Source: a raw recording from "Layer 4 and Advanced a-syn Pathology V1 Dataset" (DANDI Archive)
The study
Alpha-synuclein preformed fibrils, which seed Lewy-like aggregates, were injected into mouse primary visual cortex (V1). Neuronal calcium was then imaged in vivo to follow activity in layer 4 (other mice, GCaMP8s, 3-6 months later) and at an advanced stage (Thy1-jRGECO1a mice, 11-13 months).

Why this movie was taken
It is one of many runs collected to follow V1 activity. Live Thy1-jRGECO1a mouse 1127, 12 months after injection; fibrils or control is not stated. The run is labelled DG, read as drifting gratings; stimulus times are not stored. Two-photon imaging of jRGECO1a, a red calcium indicator in excitatory neurons that brightens when they fire; it does not label aggregates. Left: fluorescence, fixed contrast. Right: same field, dF/F above each pixel's 30th percentile in this clip, black 0% to white +45%; fine speckle is noise, embossed edges are tissue motion. Clip 0-59.6 s, 150 frames, 0.4 s apart, each averaging 4 raw frames (10 Hz), from raw frames 179-778 of 1500. Frames were rigidly aligned (shifts up to 3 px) and smoothed in time and space, so brief or fine events are blurred. Bleaching uncorrected; scale not recorded; view may be rotated or mirrored.

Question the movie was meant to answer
Which cells in this V1 field, if any, change their calcium signal during the run, when, and how are any changes distributed across the field?

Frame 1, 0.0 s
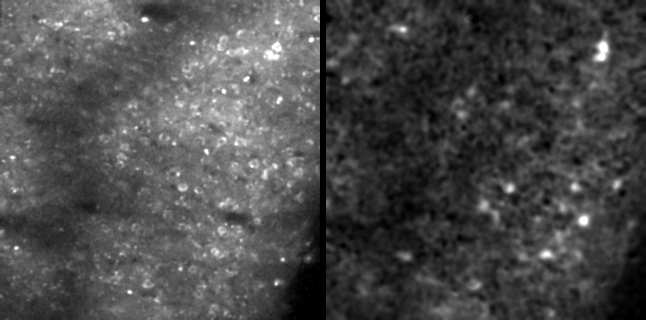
Excitatory neurons in this patch of visual cortex are sparsely active as the clip opens, with a few cells well above their own baseline while most sit near it. Many cell bodies appear as rings because jRGECO1a fills the cytoplasm and is largely kept out of the nucleus. The haze between them is probably dendrites and axons, and the dark bands are probably blood vessels or their shadows. When a neuron fires, voltage-gated channels admit calcium, which binds the indicator and brightens it; pumps and buffers then return calcium to rest over a fraction of a second to seconds.

In healthy V1, drifting gratings drive orientation-tuned neurons, and in mice neighbouring cells often prefer different orientations, so responses tend to be scattered. Alpha-synuclein aggregates could disturb synapses and excitability, but this mouse's treatment is unstated and aggregates are unlabelled.

The strongest rises are in a compact group near one edge and in several separated, soma-sized spots across the neuron-rich region shown in the close-up. Some very bright static cells or puncta show little dF/F, so brightness alone does not mean firing; they may hold more indicator, or indicator trapped in lysosomes, as reported for jRGECO1a elsewhere. One frame cannot show whether a stimulus caused this activity.

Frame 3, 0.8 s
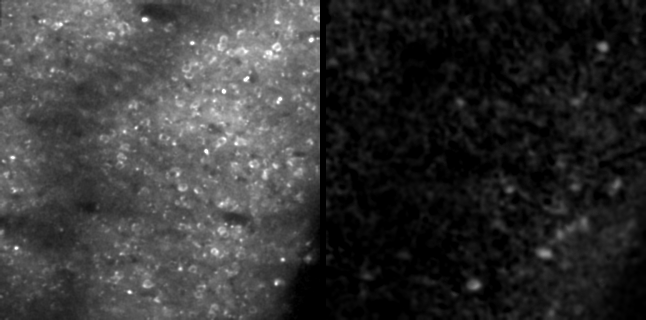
Most of the neurons that were active at the start are now returning toward baseline, as expected if they had stopped or slowed firing and pumps and buffers were clearing calcium. The compact group near the edge falls from the strongest signal to a modest one, and its lower part fades first, so it probably holds at least two cells with different firing or clearance. The separated somata beyond it also dim over 0.8 s, a speed compatible with jRGECO1a decay.

The decline is not uniform: a cell near the lower edge rises slightly and stays up while its surroundings darken, and another to its upper right keeps much of its signal, suggesting continued firing or slower clearance there.

The haze between cells drops across nearly the whole field too. Shared neuropil activity may be subsiding, but a small focus shift could contribute; the faint oblique streak near the dark vessel may likewise be motion. Without stimulus times, this cannot be called the end of a grating response.

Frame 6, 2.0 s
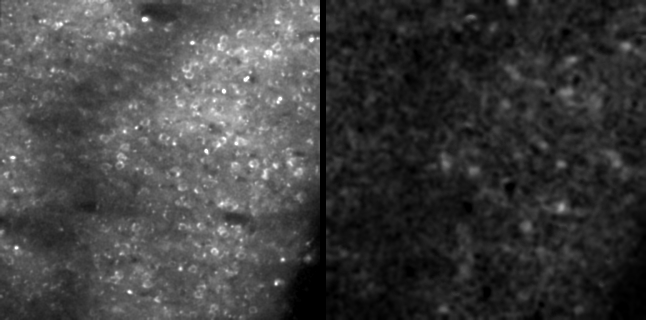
The earlier active neurons finish returning toward baseline, and a different, more weakly raised set follows. The two cells that had stayed up longest at 0.8 s, near the lower edge and to its upper right, fade over the next second. Their persistence therefore probably reflected a slightly later or slower transient, not sustained firing.

The field is nearly quiet at 1.2 s. Scattered soma-sized spots then rise through 1.6 and 2.0 s, mainly in the neuron-rich region, with no spreading front. The haze between cells also lifts broadly, as weak shared neuropil input could produce.

Several somata stay as dark spots against the rising haze, including one that was raised at 0.8 s. The simplest reading is that these cells have stopped firing and do not join the new rise: they sit only a few percent below their own baseline while the tissue around them brightens. Somatic rings keep their outlines and places, so tissue motion is unlikely to explain the whole pattern. The new spots are weak, however, and with one such rise so far, recruitment of a second ensemble is only tentative.

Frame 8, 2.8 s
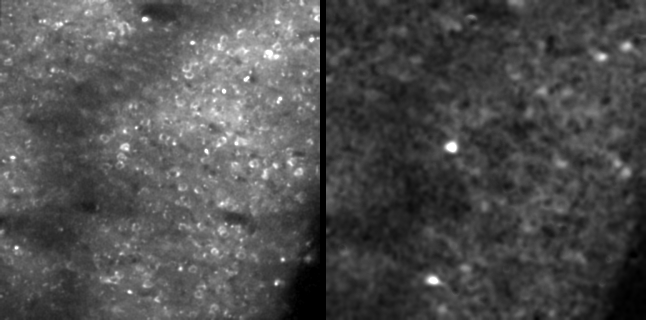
Two well-separated neurons now produce the clearest calcium transients since the opening, probably each from a burst of spikes. One lies beside the dark band and the other nearer the lower edge. Both are only partly raised at 2.4 s, then reach the top of the dF/F scale by 2.8 s, and the first visibly brightens within its ring in the fluorescence. Their immediate neighbours do not jump with them, which favours firing over tissue motion. A cell just below the first was raised at 2.0 s and has faded, so adjacent neurons are active at different times.

Most of the weak set from 2.0 s declines, some cells after a small peak at 2.4 s. At the upper far edge, the lower cell of the opening group fires again and joins a neighbour that rose just before it.

The haze rises further, consistent with shared neuropil input, and it fills in the dark soma spots as it brightens around and over them. The two strong cells could share an input or coincide by chance; one event cannot tell.

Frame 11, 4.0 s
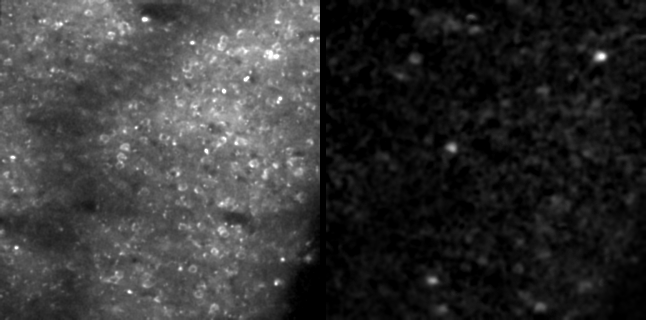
The two strongly active neurons hold a high calcium signal for several hundred milliseconds and then recover, as expected once firing slows and calcium is cleared. The cell beside the dark band stays at the top of the dF/F scale through 3.6 s, and the one near the lower edge only starts to dim by then; both are clearly lower at 4.0 s. Because the scale clips, the true peaks and the start of the fall are hidden.

Other neurons follow their own timing. Of the pair near the upper far edge, the outermost fades from 3.2 s while the other climbs and stays high to 4.0 s, suggesting later or longer firing. A few scattered somata rise weakly at 3.2 or 3.6 s, with no spreading front.

The haze falls, mostly after 3.2 s, to near baseline across the field, probably as shared neuropil input subsides. Bright static puncta hold nearly steady through this fall and the rings keep their outlines, so a focus shift or a change in illumination is not needed to explain it.

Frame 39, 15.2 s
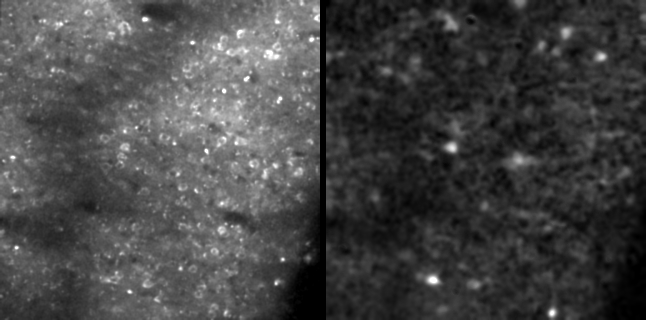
The two neurons that fired together at 2.8 s, one beside the dark band and one near the lower edge, have now fired together in three further episodes, at 6.8, 11.2 and 14.8 s. With the first, that makes four joint bursts at about 4 s spacing, so chance is unlikely and shared timed input or similar tuning is favoured. In the present episode both are weak at 14.4 s, brighten sharply by 14.8 s and remain raised now.

Their companions change. At 6.8 s scattered cells along the upper and far edges join. The 11.2 s episode is the broadest, with many somata and a strong rise in haze, consistent with a field-wide increase in drive; haze drops first, and one central cell peaks at 11.6 s and outlasts it. The present rise is weaker, with a few cells near the upper far edge and a diffuse central patch, perhaps an out-of-focus soma.

The neuron just below the dark-band cell follows its own timing. It fires strongly at 9.6 s, before the pair, stays high through 10.8 s, and rises again near 12.4 s when the pair is silent. Touching neighbours therefore need not share a response. Without stimulus times, gratings remain an unproven cause.

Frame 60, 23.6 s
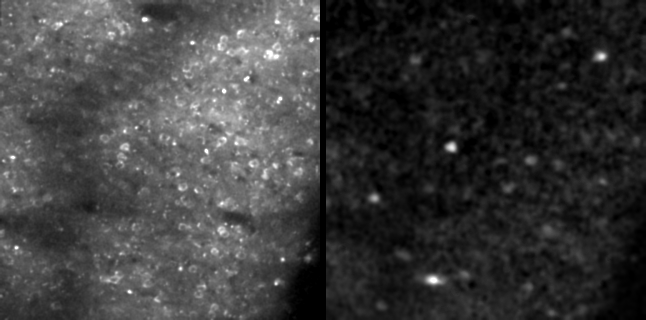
The same two neurons, one beside the dark band and one near the lower edge, have fired together twice more, near 18.8 and 23 s, so they now look like a regularly co-active pair. At 18.8-19.2 s both are near the top of the scale in a broad episode with a strong rise in haze; several cells toward the upper far edge outlast them to 19.6 s. In the present episode both rise at 22.4 s, are at the top of the scale by 22.8 s and begin to fall now. The haze lifts with them but drops first, as brief shared input followed by slower somatic calcium clearance could produce.

Activity between these bursts belongs to other cells. The neuron just below the dark-band cell rises alone near 16.8 s, and two cells at the upper far edge rise modestly at 21.2 s while the pair is quiet.

The pair's partners vary: the upper far-edge neuron joins as before, and a cell across the dark band is now clearly active, while others active at 19 s are not. The pair's peaks near 3, 7, 11, 15, 19 and 23 s follow a steady 4 s spacing. A repeating grating sequence would produce this; a regular spontaneous rhythm is less likely but not excluded.

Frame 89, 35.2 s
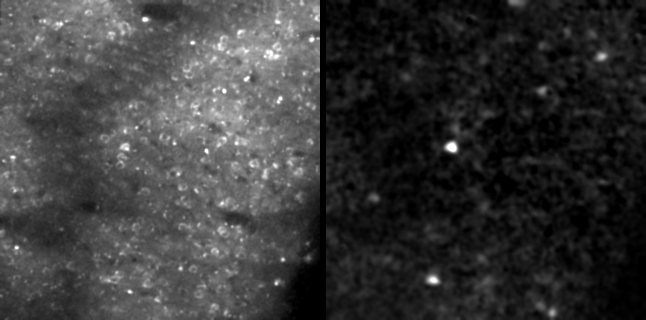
The co-active pair fires again, this time against quiet surroundings and for the third time in this interval, after bursts at 26.8 and 31.2 s. The steady 4 s spacing continues. The dark-band cell leads its lower-edge partner slightly, both are strong by 34.8 s, and the former, at the top of the scale now, brightens visibly in the fluorescence. The haze stays low, so the pair does not need a large field-wide rise. The upper far-edge neuron joins moderately and the one across the dark band only weakly.

The earlier bursts had different companions. At 27.2 s a central neuron and a few cells near the upper border and far edge come close to the top of the scale and outlast the pair. At 31.2 s scattered somata rise with the haze, including one toward the far lower edge that stays high after the pair. Beside the dark band, the uppermost and lowest of three stacked somata rise while the middle one stays flat, a sign of cell-specific drive.

Almost the whole field falls below baseline by 32.8 s, much as it has after other bursts. Rings and bright static puncta are preserved, so withdrawal of neuropil activity fits better than a focus shift. Timed drive such as gratings is increasingly likely, though stimulus times are missing.

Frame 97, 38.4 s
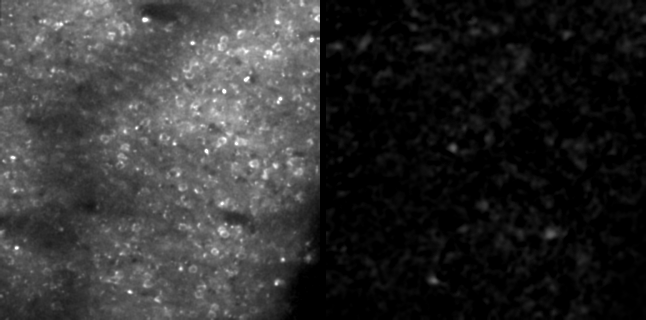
The co-active pair recovers from its burst as firing slows and calcium is cleared. The partner near the lower edge dims first, while the dark-band cell stays strong to 35.6 s; both are close to baseline by 36.8 s. A different, weaker set of scattered somata between the dark band and the far edge is raised at about 36.4 s, as if activity passed to other cells. At the upper far edge, the neuron that joined the pair falls silent while its neighbour just above rises to a peak at 36.8 s, so these two adjacent cells are driven at different times.

Almost the whole field falls below baseline by 38.0 s, as at 32.8 s. Somatic rings remain sharp and in place, which favours reduced shared neuropil signal over a focus shift. Part of such a dip is expected anyway, because baseline is set near the lower end of each pixel's own range.

The pair now rises together again, weakly, with a cell beside the small dark gap. This comes about 4 s after its last onset, continuing the regular rhythm and again consistent with a repeating drive.

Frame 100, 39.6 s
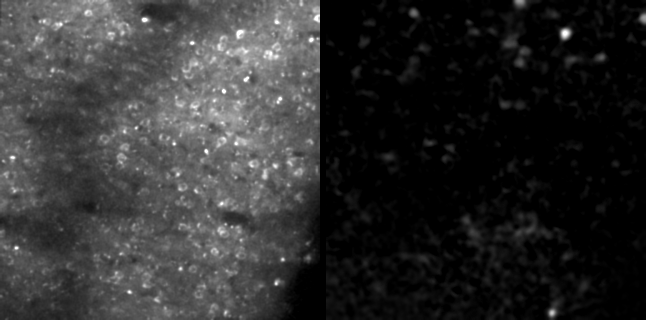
The co-active pair reaches a brief peak, and the strongest signal then passes to neurons near the field's edges. The dark-band cell and its lower-edge partner peak at 38.8 s, decline by 39.2 s and are near baseline now, so this burst is shorter than the one at 34.8 s. The usual upper far-edge neuron also rises and falls. A different neuron, closer to the upper border, rises with them but stays near the top of the scale, and its soma brightens visibly in the fluorescence, suggesting stronger or longer firing. A soma at the lower border peaks later, at 39.2 s, and a few along the upper border also outlast the pair. Shared onset with different durations fits common input to cells with different tuning or excitability.

The haze lifts across the field at 38.8 s, then collapses between 39.2 and 39.6 s, leaving a diffuse lower patch. A fall this fast is within reach of the indicator, whose half-decay is 0.11-0.18 s in Thy1-jRGECO1a lines (PMC6181368). Rings and bright static puncta show no matching loss, so subsiding neuropil input is more likely than a brightness or focus change.

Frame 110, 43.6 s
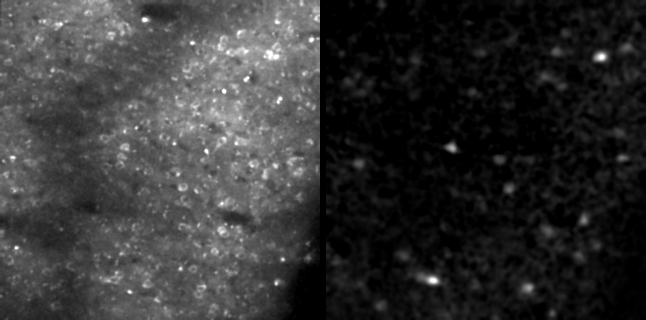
The co-active pair fires again, with a more mixed group than in its last burst. After the whole field drops below baseline at 40.4 s, a few weak somata appear by 41.6 s. A fuller set then rises: the dark-band cell, its lower-edge partner and the cell beside the small dark gap, with the neuron across the dark band joining weakly. Most strengthen by 42.8 s, when the gap cell's ring visibly brightens and the haze lifts. The usual upper far-edge neuron also joins, but the cell nearer the upper border that dominated at 39.6 s responds only weakly.

By now the haze, dark-band cell and gap cell have declined, while the lower-edge and upper far-edge neurons stay strong, suggesting longer firing or slower clearance.

This onset comes about 4 s after the last, and the pair has responded in every 4 s cycle so far without a skip. A repeating stimulus whose features favour different cells would fit, strengthening but not proving grating drive. The whole-field dip follows the burst as in other cycles and leaves the rings sharp, so reduced neuropil signal is its most likely cause.

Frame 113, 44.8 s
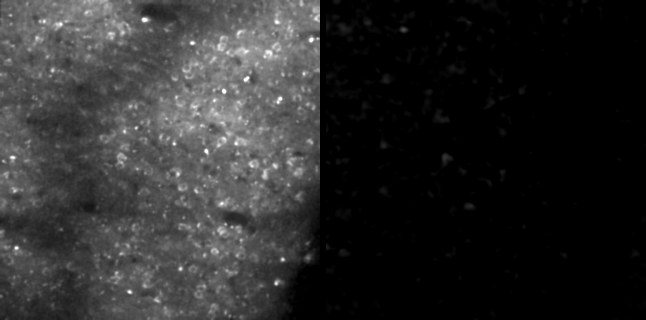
The latest ensemble falls quiet as its firing subsides and calcium is cleared. The lower-edge and upper far-edge neurons, the last strong ones, remain above their surroundings at 44.0 s but are much weaker, and no clear soma is active by 44.4 s. Because the whole field sinks below baseline at the same time, their fast fall overstates the true rate of calcium clearance.

This dip follows a peak of activity by about 1.6 s, much like those at 32.8 and 40.4 s, so the low point is a regular part of each cycle and probably reflects reduced neuropil drive after a burst.

Recovery by 44.8 s is uneven: weak spots return mainly around the dark band, while tissue toward the far and lower edges stays below baseline. Somatic rings keep their sharpness and place in every part of the field, and the unlit corner only looks larger because the dim tissue beside it has darkened. A regional difference in returning neuropil activity is therefore more likely than a tilt. The spot just below the dark-band cell is its separate neighbour, not renewed firing by the pair.

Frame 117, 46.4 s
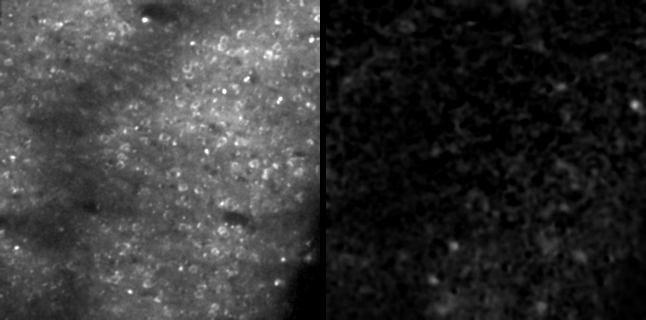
Activity returns weakly and passes between separate neurons, before any strong burst from the familiar pair. The neighbour just below the dark-band cell and a second soma farther along rise by 45.2 s. The neighbour has largely faded by 46.0 s, and the second soma dims more slowly. A soma toward the upper far edge is up at 45.6 and 46.0 s, then weakens. Another right at the far edge appears at 46.0 s and is the strongest now, joined by a few cells toward the lower border. Brief, staggered transients like these probably reflect small spike bursts in different cells.

The haze recovers first on the dark-band side, then toward the far and lower edges about half a second to a second later. A spreading cortical wave could do this, but static puncta lose about 4-5% of their contrast from 45.6 s and some dF/F patches look diffuse or ring-shaped, so a slight focus shift contributes and a wave cannot be claimed. Some weak somatic rises may share that cause, especially the broad patches near the lower vessel.

The lower-edge neuron is just beginning to rise, about 4 s after its last onset, so the regular rhythm appears to continue even in this weak interval.

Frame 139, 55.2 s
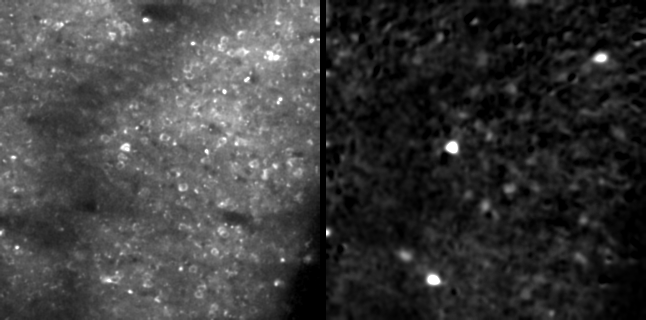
The co-active pair fires strongly together again after two weaker cycles. Near 47 s the lower-edge neuron nearly reaches the top of the scale while the dark-band cell responds at about half that, and the upper far-edge neuron follows at 47.6 s. Near 50.8 s the lower-edge neuron rises moderately and the dark-band cell barely, so the pair's members can be scaled separately. Scattered somata and the haze are then raised, and cells toward the upper far edge strengthen and outlast the haze to 52.0 s.

A soma just above the dark-band cell reaches the top of the scale at 53.2-53.6 s and is gone by 54.4 s. It may have fired, but this is when the tissue is most displaced: static puncta lose about 17% of their contrast, rings distort and streaks appear. The soma also brightens across its whole disc instead of as a ring, so a cell moving into the focal plane is a serious alternative.

The dark-band cell then leads: it is strong at 54.4 s while its lower-edge partner is only half raised. Both are at the top of the scale from 54.8 s and brighten in the fluorescence, joined by the upper far-edge neuron. Low haze favours selective input over field-wide drive. This burst comes about 4 s after the weak one, so no cycle has been skipped.

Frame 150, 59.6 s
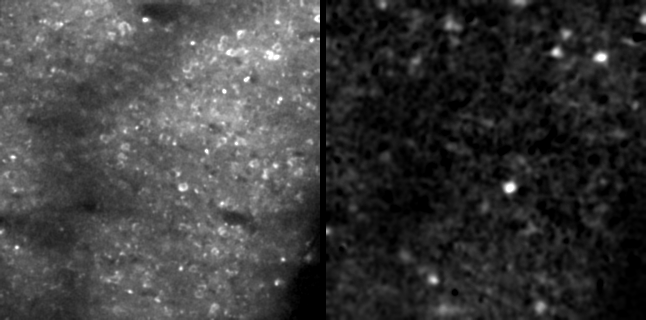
The co-active pair recovers, then rejoins a wider ensemble whose activity shifts to other neurons as the clip ends. The dark-band cell, its lower-edge partner and the upper far-edge neuron dim together at 56.0 s and are quiet by 56.8 s, so spiking has probably slowed and calcium is being cleared. The field falls below baseline meanwhile, exaggerating their decline. Separate somata rise weakly at 57.6 and 58.0 s.

By 58.8 s the haze lifts and the pair returns, the dark-band cell only moderately. By 59.6 s it is nearly quiet and its partner weaker, while a central neuron, whose ring brightens in the fluorescence, and the upper far-edge cell reach the top of the scale. Neurons near the latter and a lower-border soma are also raised, echoing the handover at 39.6 s.

This onset, about 4 s after the last, completes an unbroken series of 4 s cycles in the pair and fits repeated drive through differently tuned cells, although stimulus times are missing. Activity is otherwise sparse and scattered, with variable partners; nothing here distinguishes fibril-injected from control cortex.

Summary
Excitatory neurons here fire in brief, scattered bursts: spikes admit calcium, jRGECO1a brightens, and pumps and buffers restore rest, usually within about a second. The movie opens as one ensemble subsides, and a nearly quiet field follows by 1.2 s. From then on a steady 4 s rhythm runs to the end, with peaks near 3, 7, 11, 15, 19 s and so on to 59 s.

Three well-separated neurons rise in all 15 cycles: one beside the dark band, one near the lower edge and one at the upper far edge, which usually peaks slightly later. Their strength varies; the dark-band cell is weakest near 47, 51 and 59 s yet at the top of the scale at 55 s. Most other neurons join only some cycles. The haze between cells rises and falls with the same period, as shared neuropil input would. Activity passes to other neurons late in some cycles, as at 39.6 and 59.6 s. A few cells fire off the beat, notably the one just below the dark-band cell at 9.6-10.8 s.

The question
Largely answered for which cells, when and where; the cause is inferred. The clearest changes are in the dark-band and lower-edge neurons (2.8, 35.2, 55.2 s), the upper far-edge neuron (4.0, 43.6, 59.6 s), a separate cell nearer the upper border (39.6 s) and a central neuron (0.0, 11.6, 59.6 s). Active cells are scattered, without a convincing spreading front. Touching somata beside the dark band respond at different times.

Tissue motion is small until about 51.6 s, apart from a slight focus change near 46 s. Between about 51.6 and 55 s it is substantial, so weak or brief spots there, including a soma at 53.2 s, are uncertain.

The regular rhythm makes timed drive, such as gratings, the likeliest cause. A second run from this mouse at the same age shows a 4 s rhythm at nearly the same phase relative to the run's start, whereas runs from two other mice show no reliable one. Stimulus times are missing, so this remains inference, and orientation tuning cannot be read. The movie says nothing about fibril effects.

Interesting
1. Three neurons respond in every cycle, but with changing strength, while most others skip cycles. Changing grating direction could do this, as could fluctuating arousal. I am confident of the rhythm, not its cause. Align the full run to stimulus logs and pupil or running records, and compare with blank-screen runs.

2. The dark-band and lower-edge neurons peak together and tend to be strong or weak in the same cycles, despite their separation. The neuron just below the former instead fires mostly in the first 20 s and largely outside the beat. Similar tuning or shared input to the pair is probable; direct connection is only a guess. Measure tuning and trial-to-trial correlations after removing neuropil signal, then test coupling by stimulating one cell optogenetically.

3. The haze rises by about 10% from trough to peak of each cycle, while bright static puncta, probably indicator trapped in lysosomes, do not follow it. That argues against laser, absorption or focus changes as the main cause and favours neuropil activity, which in mouse V1 answers gratings more reliably than neighbouring somata (PMC5519560). The dips below baseline need not mean suppression, because baseline is each pixel's 30th percentile and the field slowly dims. Image blank-screen periods to set a true baseline, and repeat with the screen shielded to exclude stray light.

